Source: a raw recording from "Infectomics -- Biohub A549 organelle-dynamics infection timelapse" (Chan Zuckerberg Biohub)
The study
Live A549 human lung adenocarcinoma cells carrying fluorescent reporters are filmed in 3D over time on Mantis, a correlative label-free and light-sheet microscope. The archive covers uninfected, Zika-infected and Dengue-infected cells; with this marker there are 30 Zika fields (five wells) and 6 uninfected control fields (one well).

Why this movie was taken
It is one of many fields in a collection on organelle dynamics during infection, not chosen for what it shows, and may be uneventful. Well A3, Zika virus at MOI 5. Left panel: fluorescence, green = TOMM20 (mitochondria), magenta = pAL17 (viral infection reporter). From general knowledge, not the record, such flavivirus sensors are anchored in the endoplasmic reticulum and move into the nucleus once cut by the viral protease. Right panel: label-free phase of the same field, one plane. 61 frames, 30 min apart, from 5 h to 35 h after infection (taking the archive's 'hours post perturbation' as the first frame); 0.227 µm per pixel. Fluorescence is a projection that may not span the whole cell depth, with gamma 0.7 and fixed contrast; the brightest parts can saturate. Bleaching, drift and focus are uncorrected. Fields of one well may overlap.

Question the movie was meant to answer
Do mitochondria, the infection reporter's brightness and location, and cell shape or number change over this period, and if so, when and in which cells?

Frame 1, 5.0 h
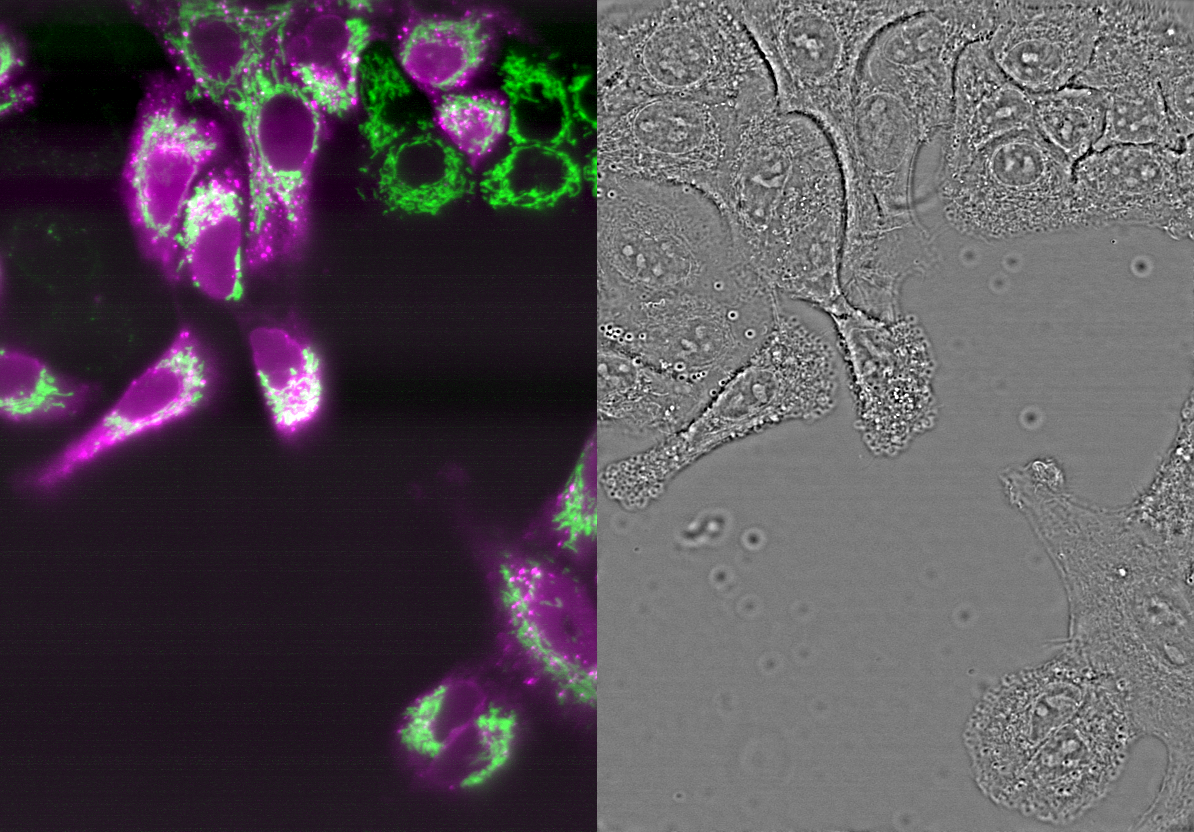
These are A549 cells, a lung epithelial tumour line that grows as a cohesive sheet and migrates into open space. Their TOMM20-marked mitochondria normally form a network that fuses, divides and moves along microtubules. Zika enters by endocytosis, translates its polyprotein at the ER and remodels that membrane into replication sites. The viral protease should cut pAL17 from its ER anchor and release it into the nucleus, so the movie asks when that happens in each cell and whether mitochondria and cell shape follow.

At 5 h the cells look healthy: they are spread, with distinct nucleoli, in a sheet with a free edge and a few outlying cells, one of them with two nuclei. Mitochondria are mostly threads around the nucleus, though in several cells they crowd to one side.

Reporter expression is uneven. Some cells carry TOMM20 with almost no pAL17, and a large flat cell shows little of either, so a dark cell cannot be called uninfected. Several cells already have pAL17 filling the nucleus, one more strongly than its cytoplasm. Because viral protein is usually scarce this early, that is probably partly baseline leak or uncleaved sensor above and below the nucleus; a later rise within the same cell would be better evidence. The cytoplasmic pAL17 spots may be ER clumps or lysosomes.

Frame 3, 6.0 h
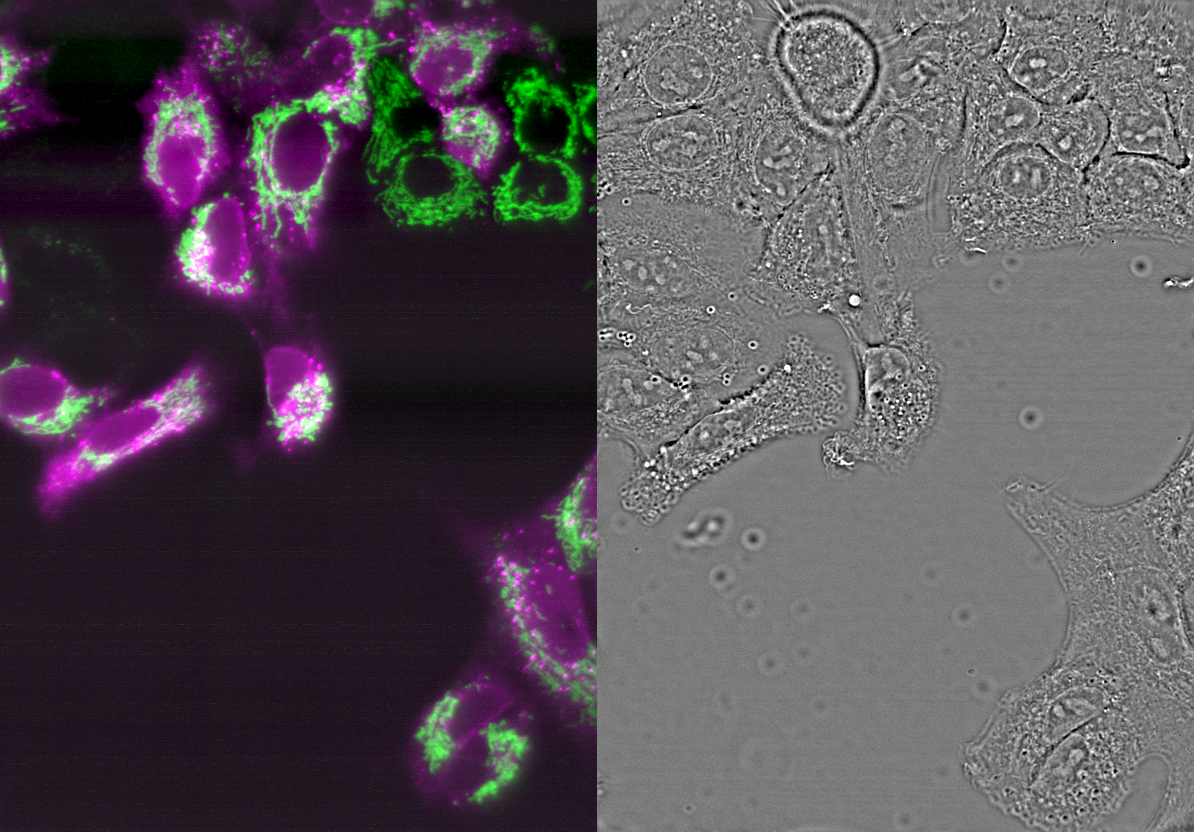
A cell in the sheet has rounded up between 5.5 and 6.0 h, most likely to enter mitosis. It was flat with a clear nucleus and nucleoli; now it has a thick refractile rim, a granular interior without a distinct nucleus, and thin strands at its edge that look like retraction fibres. Its mitochondrial threads have given way to a faint, speckled patch, but fragmentation cannot be separated from its body rising out of the projected depth. A dying cell could also round up, so separation into two daughters would be the test.

Other cells keep crawling and repositioning their organelles. In one cell behind the free edge, mitochondria move from one end of the nucleus to its side over the hour, probably as the cell turns and its microtubules reorient. The elongated outlying cell shortens and broadens. Nuclear pAL17 shows no sustained rise in any cell, and the TOMM20-only cells stay dark, so there is still no clear protease signal.

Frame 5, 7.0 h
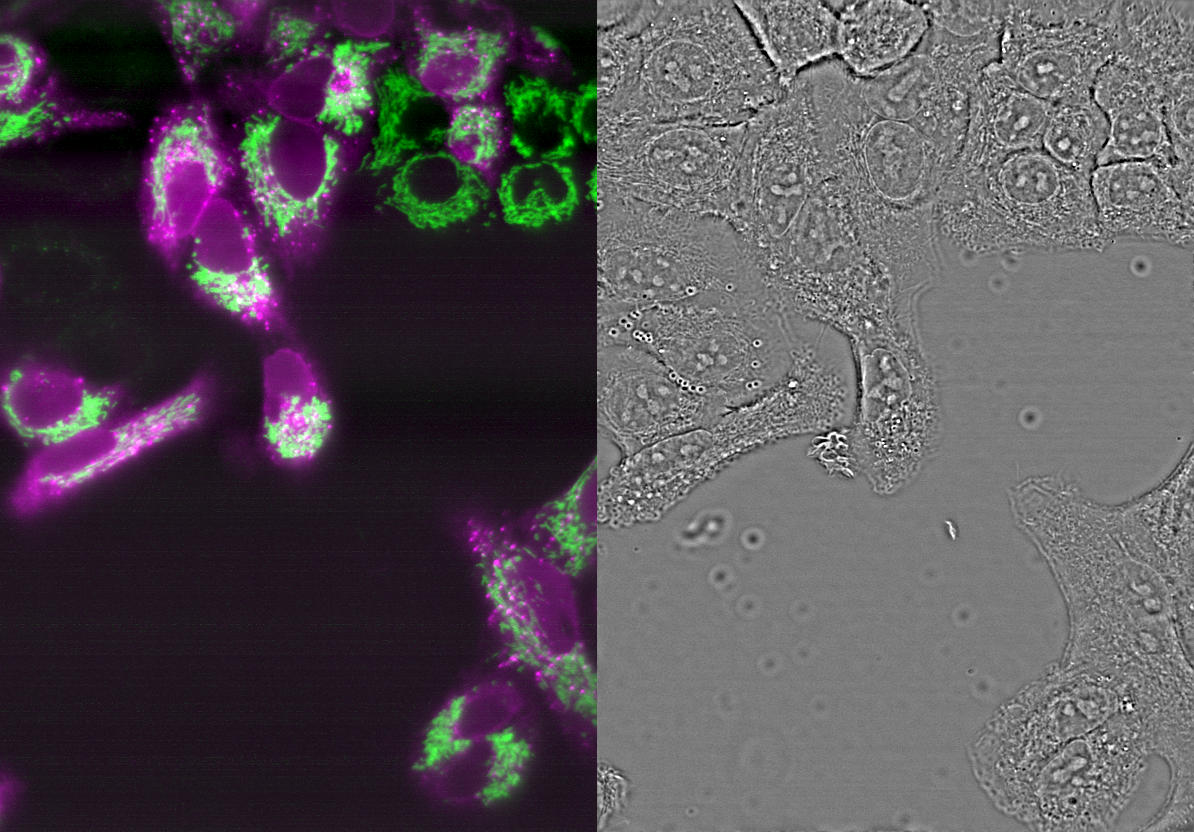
The rounded cell has divided, which settles the question left at 6.0 h: it was in mitosis, not dying. Two rounded, touching daughters are present at 6.5 h, and by 7.0 h they are broadening and regaining angular outlines as they begin to respread. Each sits over its own patch of TOMM20 and pAL17, so both apparently inherited mitochondria and the reporter. Completing division suggests that any infection in this cell had not yet blocked the cell cycle, but does not show it was uninfected.

In the cell behind the free edge, mitochondria swing again, from beside the nucleus to its gap-facing pole, mostly by 6.5 h, while the nucleus comes to abut its neighbour's. This quick shift probably reflects repolarisation, with motors and microtubules carrying the network. The elongated cell slides lengthwise, its mitochondria lying along its axis. Nuclear pAL17 shows no convincing rise, so these movements need no viral explanation.

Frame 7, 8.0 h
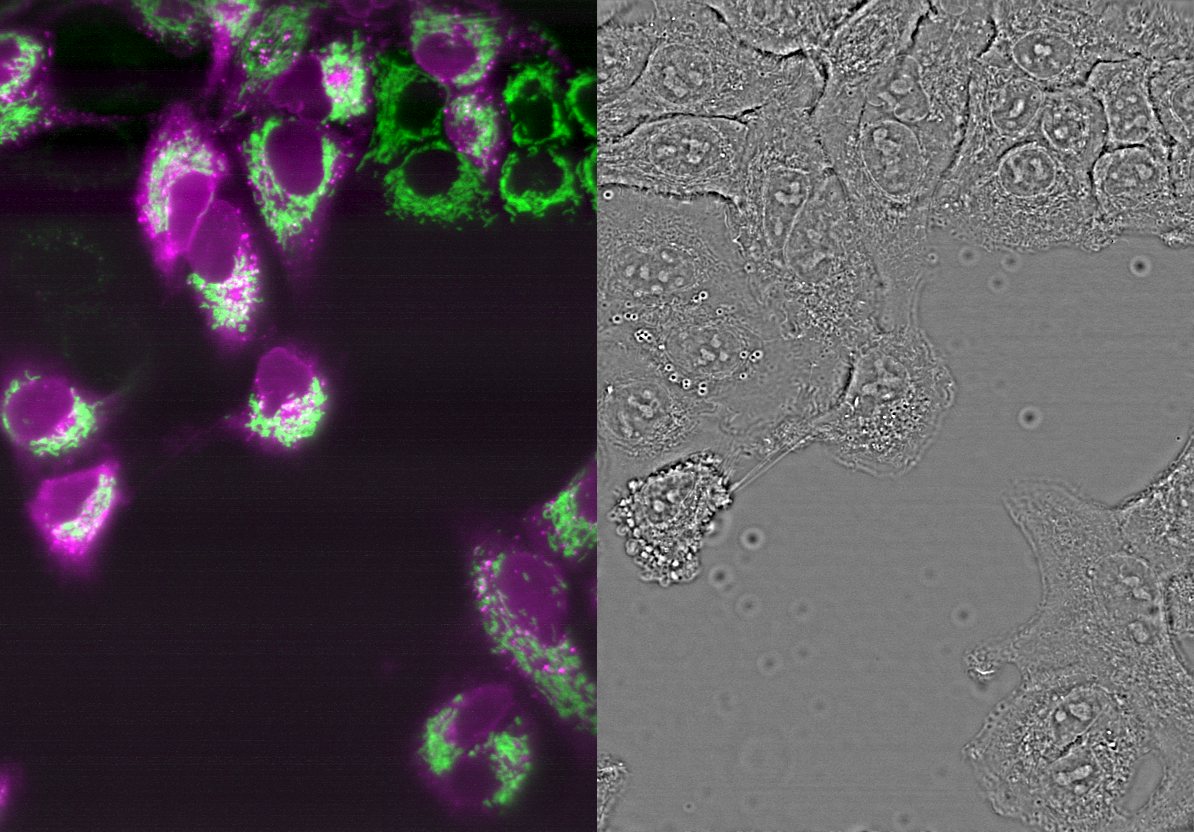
The elongated outlying cell abruptly contracts between 7.5 and 8.0 h, probably because actomyosin tension pulls its attached end free. Until 7.5 h it is still stretched out; half an hour later it is a compact body with a knobbly, bleb-like edge, joined to a neighbour by thin strands that look like retraction fibres. Its nucleus remains visible and its mitochondria still form a band of threads beside it, which argues against completed death or full mitotic breakdown. Early death or preparation for division remain possible, and respreading, division or collapse would separate these. Its pAL17 brightens over the whole body, as expected when a cell thickens, so this is not evidence of cleavage.

The neighbouring outlying cell instead broadens, its mitochondria remaining clustered at one nuclear pole. The two daughters continue to flatten into the sheet, and thread-like TOMM20 is visible there again. No cell shows a convincing shift of pAL17 into the nucleus.

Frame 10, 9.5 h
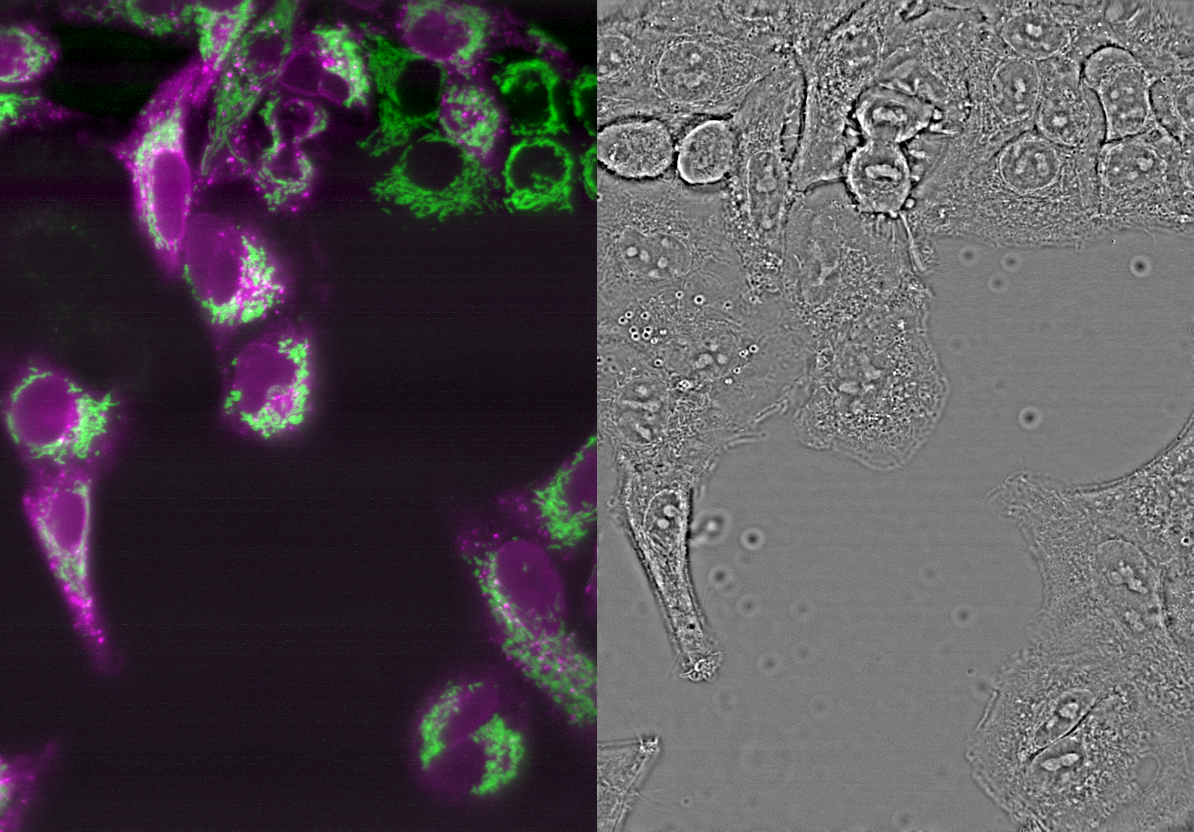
Two more cells divide, and the contracted outlying cell recovers. Behind the free edge, a cell is still flat at 9.0 h, with mitochondria ringing its nucleus. By 9.5 h it is two rounded, touching daughters with dense bars inside, probably chromatin, and retraction fibres around them, so most of mitosis fits within about 30 min. TOMM20 outlines both daughters, showing that mitochondria were shared between them. Nuclear envelope breakdown should mix nuclear and cytoplasmic pAL17, so their nuclear signal needs a fresh baseline. A neighbour with almost no reporter swells into a refractile lens by 9.0 h and is two rounded bodies by 9.5 h, most likely daughters. Infection status is unknown in both.

The contracted cell smooths its blebs and stretches steadily into a spindle, its nucleus intact and mitochondria drawn along its axis. This argues against the death or division considered at 8.0 h and fits release and readhesion. Its pAL17 dims as it thins, supporting a thickness effect. No cell shows clear nuclear accumulation.

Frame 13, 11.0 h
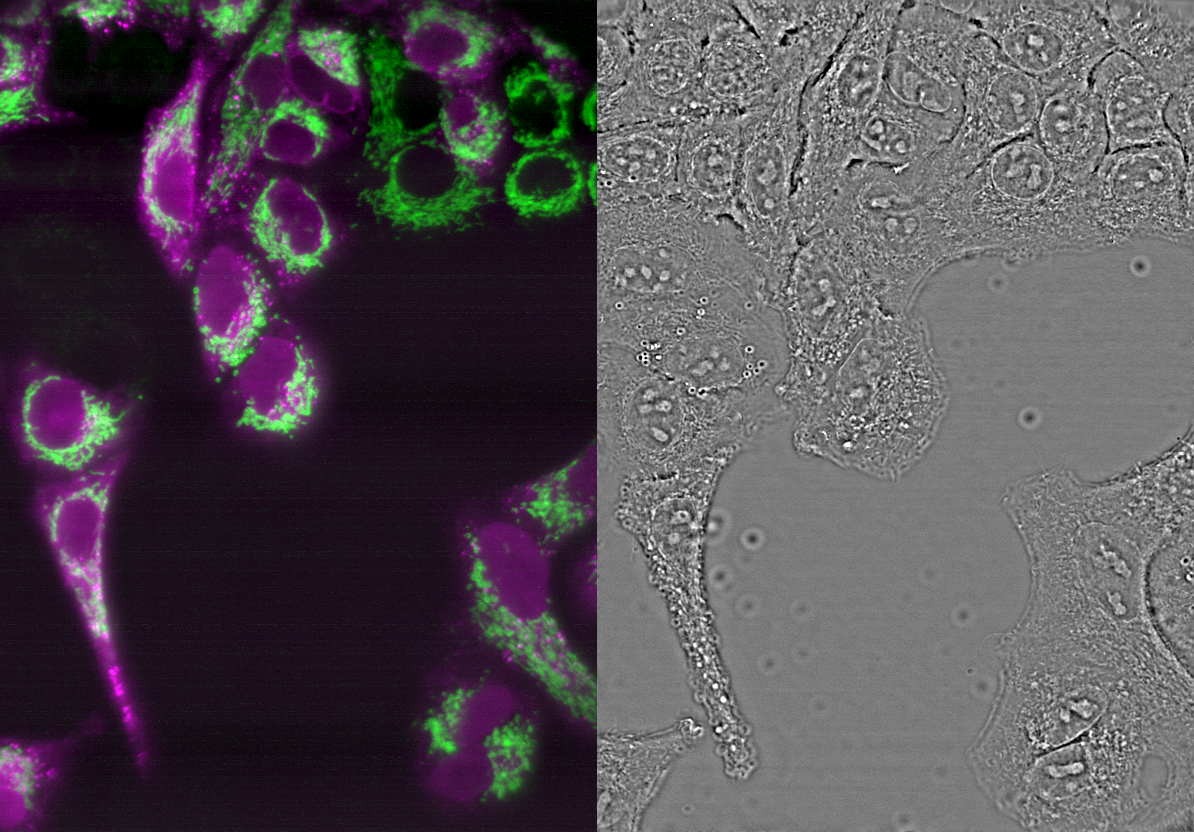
The sheet is still proliferating: both newly divided pairs re-enter interphase, and another cell divides. By 10.0 h the reporter-positive daughters have flattened, with separate nuclei, and TOMM20 threads already surround each one. By 11.0 h nucleoli are distinct, so nuclei and mitochondrial networks reassemble quickly. Their nuclear pAL17 stays moderate after the envelope reforms, giving the fresh baseline needed. The nearly reporter-dark pair flattens too, confirming division. Behind it, another nearly dark cell is a refractile sphere at 10.5 h and two flat, nucleated cells occupy its place by 11.0 h, most likely its daughters.

The spindle-shaped outlying cell keeps lengthening into the gap, its nucleus staying near the sheet while mitochondria extend into the base of its process. pAL17 remains in the thin tip, probably in ER or vesicles carried there. In two free-edge cells nuclear pAL17 looks more even as cytoplasmic spots thin out, but without a clear rise, so protease activity remains unproven. No cell visibly dies.

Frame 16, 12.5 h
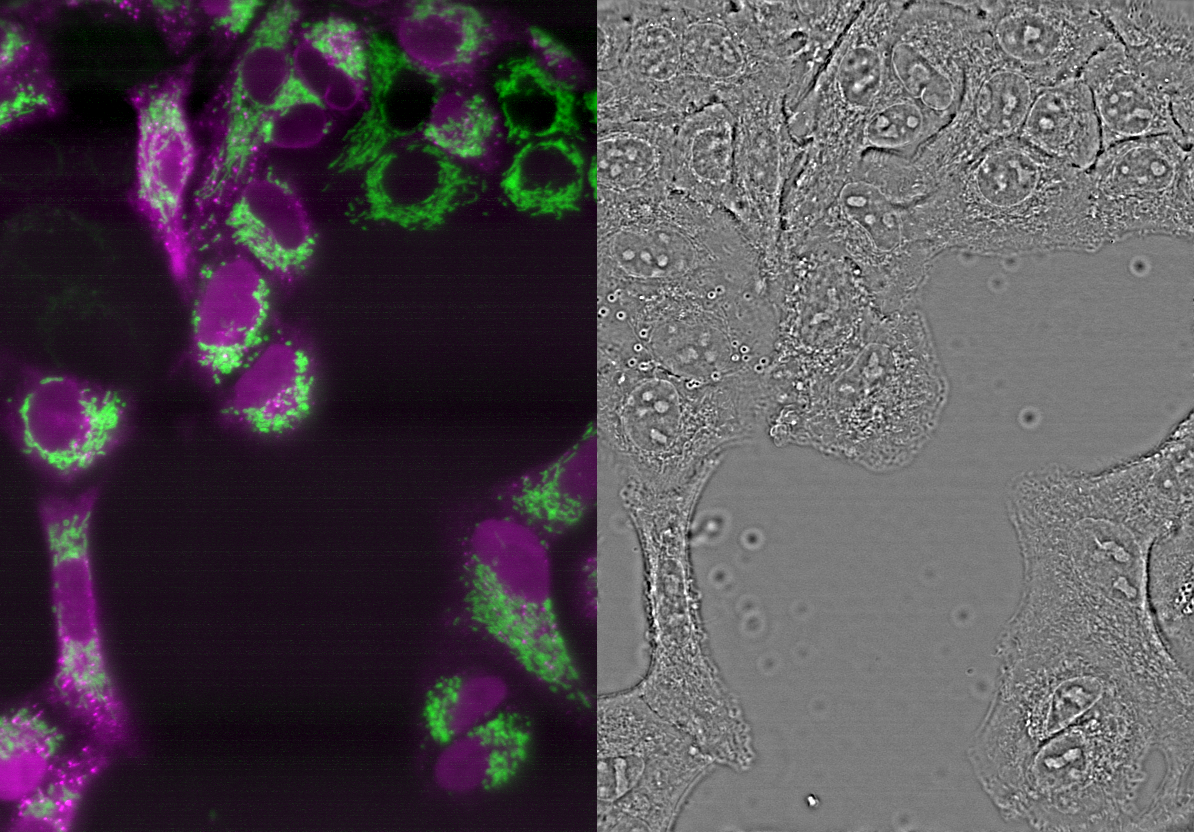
The spindle-shaped cell turns its thin process into a new anchorage and pulls its nucleus toward it. By 11.5 h the tip meets a protrusion from the neighbouring cell, and by 12.0 h it has fanned into a broad lamella, so the cell bridges the gap between that neighbour and the sheet. The nucleus hardly moves until the tip begins to spread, then travels about one nuclear length in an hour and becomes narrower and straight-sided. Probably actomyosin tension between the two attachments squeezes and drags it. Mitochondria gather at both nuclear poles, leaving only thin threads alongside, as expected where the nucleus fills the narrow waist. The pAL17 spots packed in the thin tip spread into the lamella, which suits ER or vesicles entering newly widened cytoplasm.

Elsewhere mitochondria shift around their nuclei, threadlike in most cells but shortening in the free-edge pair. No new division or death is visible. A possible early protease signal appears: in the free-edge pair and both nuclei of the outlying two-nucleus cell, nuclear pAL17 holds or rises while cytoplasmic pAL17 drains away, so the nuclear-to-cytoplasmic ratio passes 1, from about 0.5-0.9 at 9.5 h. The bridging cell stays near 0.8.

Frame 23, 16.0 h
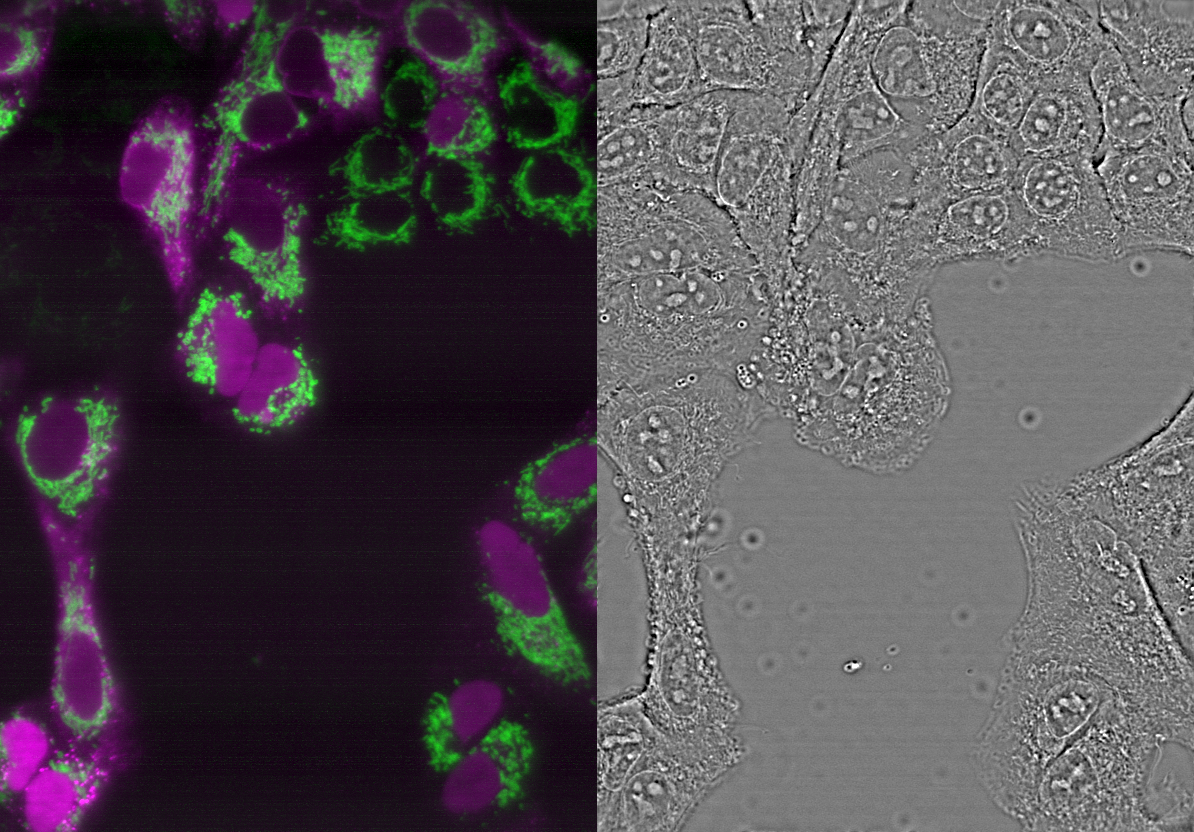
The first convincing signs of viral protease activity appear, in several cells. In the neighbour joined to the far end of the bridging cell, nuclear pAL17 climbs by about 40% from 12.5 to 15.5 h and becomes the brightest in the field, while much cytoplasmic spotting is lost. The cell stays flat with clear nucleoli, so thickening is an unlikely cause; sensor cleaved at the ER and imported probably is. A second cell pressed against it has an equally bright nucleus.

The same shift, at lower brightness, occurs in the free-edge pair, the two-nucleus cell, two of its neighbours and a small sheet cell. Their nuclear-to-cytoplasmic ratio reaches about 1.5-5, while the bridging cell and others stay near 0.7 and their nuclei dim. A similar sensor began entering nuclei about 8 h after dengue infection (PMC9640912).

Two TOMM20-only cells divide in turn: one is rounded at 14 h, the other at 15 h, and by 16 h four flat cells ring their nuclei with mitochondrial networks. The bridging cell's nucleus completes its passage and rounds up near its new anchorage.

In the free-edge pair the nuclei press together, mitochondria become short and rounded, and the upper nucleus starts to flatten against crowded cytoplasm. With their nuclear pAL17 holding while other nuclei fade, infection is the likelier cause, though stress remains possible.

